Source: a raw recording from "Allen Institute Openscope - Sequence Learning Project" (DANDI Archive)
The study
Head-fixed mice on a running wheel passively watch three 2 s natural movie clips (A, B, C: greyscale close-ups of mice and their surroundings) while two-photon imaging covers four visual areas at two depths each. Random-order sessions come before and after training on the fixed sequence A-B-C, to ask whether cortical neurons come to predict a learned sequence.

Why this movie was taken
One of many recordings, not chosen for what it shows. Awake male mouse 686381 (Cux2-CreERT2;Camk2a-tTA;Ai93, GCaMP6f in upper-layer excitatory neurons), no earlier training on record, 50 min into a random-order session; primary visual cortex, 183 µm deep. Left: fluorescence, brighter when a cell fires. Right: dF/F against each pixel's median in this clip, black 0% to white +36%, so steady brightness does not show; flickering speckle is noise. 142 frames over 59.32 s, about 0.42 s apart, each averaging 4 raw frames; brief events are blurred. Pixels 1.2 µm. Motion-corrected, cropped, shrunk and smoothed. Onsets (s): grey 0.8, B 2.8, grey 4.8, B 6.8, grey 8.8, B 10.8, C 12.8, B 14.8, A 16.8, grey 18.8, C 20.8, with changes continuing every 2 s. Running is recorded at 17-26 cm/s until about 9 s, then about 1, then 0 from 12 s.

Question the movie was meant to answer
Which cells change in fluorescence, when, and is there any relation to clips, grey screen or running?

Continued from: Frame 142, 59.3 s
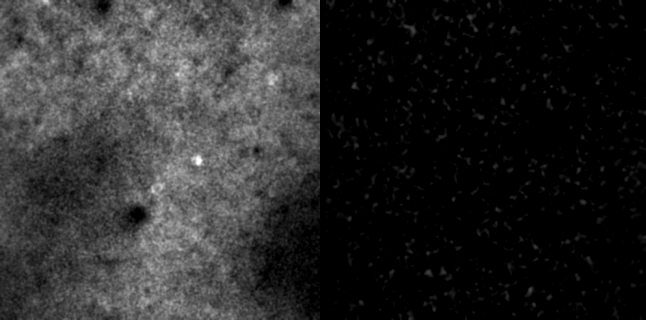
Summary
Layer 2/3 excitatory neurons in V1 combine visual, local and feedback input, and GCaMP6f turns their spike bursts into brief brightening. Here most cells stayed quiet while small, changing groups fired, usually fading within about a second as calcium cleared.

Several neurons fired at a fixed moment of one clip each time it played. An upper-left neuron fired 0.6-1.2 s into all eight Cs (0.0, 13.5, 21.9, 29.9, 35.8, 43.8, 49.6, 55.5 s), often with a top-edge partner. A right-edge neuron fired 1.0-1.3 s into all five Bs (3.8, 8.0, 11.8, 16.0, 58.1 s). A scattered group fired late in A, strongly at 18.5 and 48.4 s, partly at 28.6 s and faintly at 52.6 s. The two widest joint bursts came in grey instead, at 20.6 and 25.7 s, with a smaller one at 38.7 s. The 25.7 s burst included the central cell, whose probable dendrites lit at 26.1 s. Near-silence ended the clip. No focus shift was detectable.

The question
Largely answered for clips. Of 65 active spots, 11 were locked to a clip beyond the 1% chance level, where fewer than one is expected; a stimulus order from another session gave none. B, C and A each have such cells, though response size varies from pass to pass and the late-B upper-left neuron missed the last B. In other V1 recordings too, responses to a repeated natural movie are brief episodes, precise in time but varying in strength across weeks (PMC8397750). Neuropil was about 1% brighter in clips than in grey, a small but probably real difference. Grey did not silence cells: the two widest bursts and every burst onset of a top neuron (24.0, 32.4, 38.3, 39.1, 46.7 s) fell in grey. Running is not required, as the C and B cells respond both running and still, but one stop cannot reveal a change in gain. Learned prediction cannot be judged.

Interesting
1. The late-A group keeps its timing while its strength changes: upper-left-edge, left-hand and upper-right neurons fire 1.6-1.8 s into A, strongly at 18.5 and 48.4 s but faintly at 52.6 s. Shared image preference, recurrent connections or fluctuating arousal could explain this. Confidence is high for clip locking, low for the cause of the changing strength. Test with more repeats and pupil tracking.

2. The grey bursts at 20.6 and 25.7 s recruit mostly different neurons but share at least two, and neither recruits the C or B neurons above. They may be spontaneous ensembles, or, at 20.6 s only, an early response to C that did not recur at later C onsets. Confidence is high for joint firing, low for cause. Test with long grey recordings and shuffled event times.

3. The central cell has high resting fluorescence yet can respond strongly. It may express more GCaMP6f, have altered calcium handling or fire tonically. Confidence is high for the response, low for the explanation. Test with targeted electrical recording and a structural label.

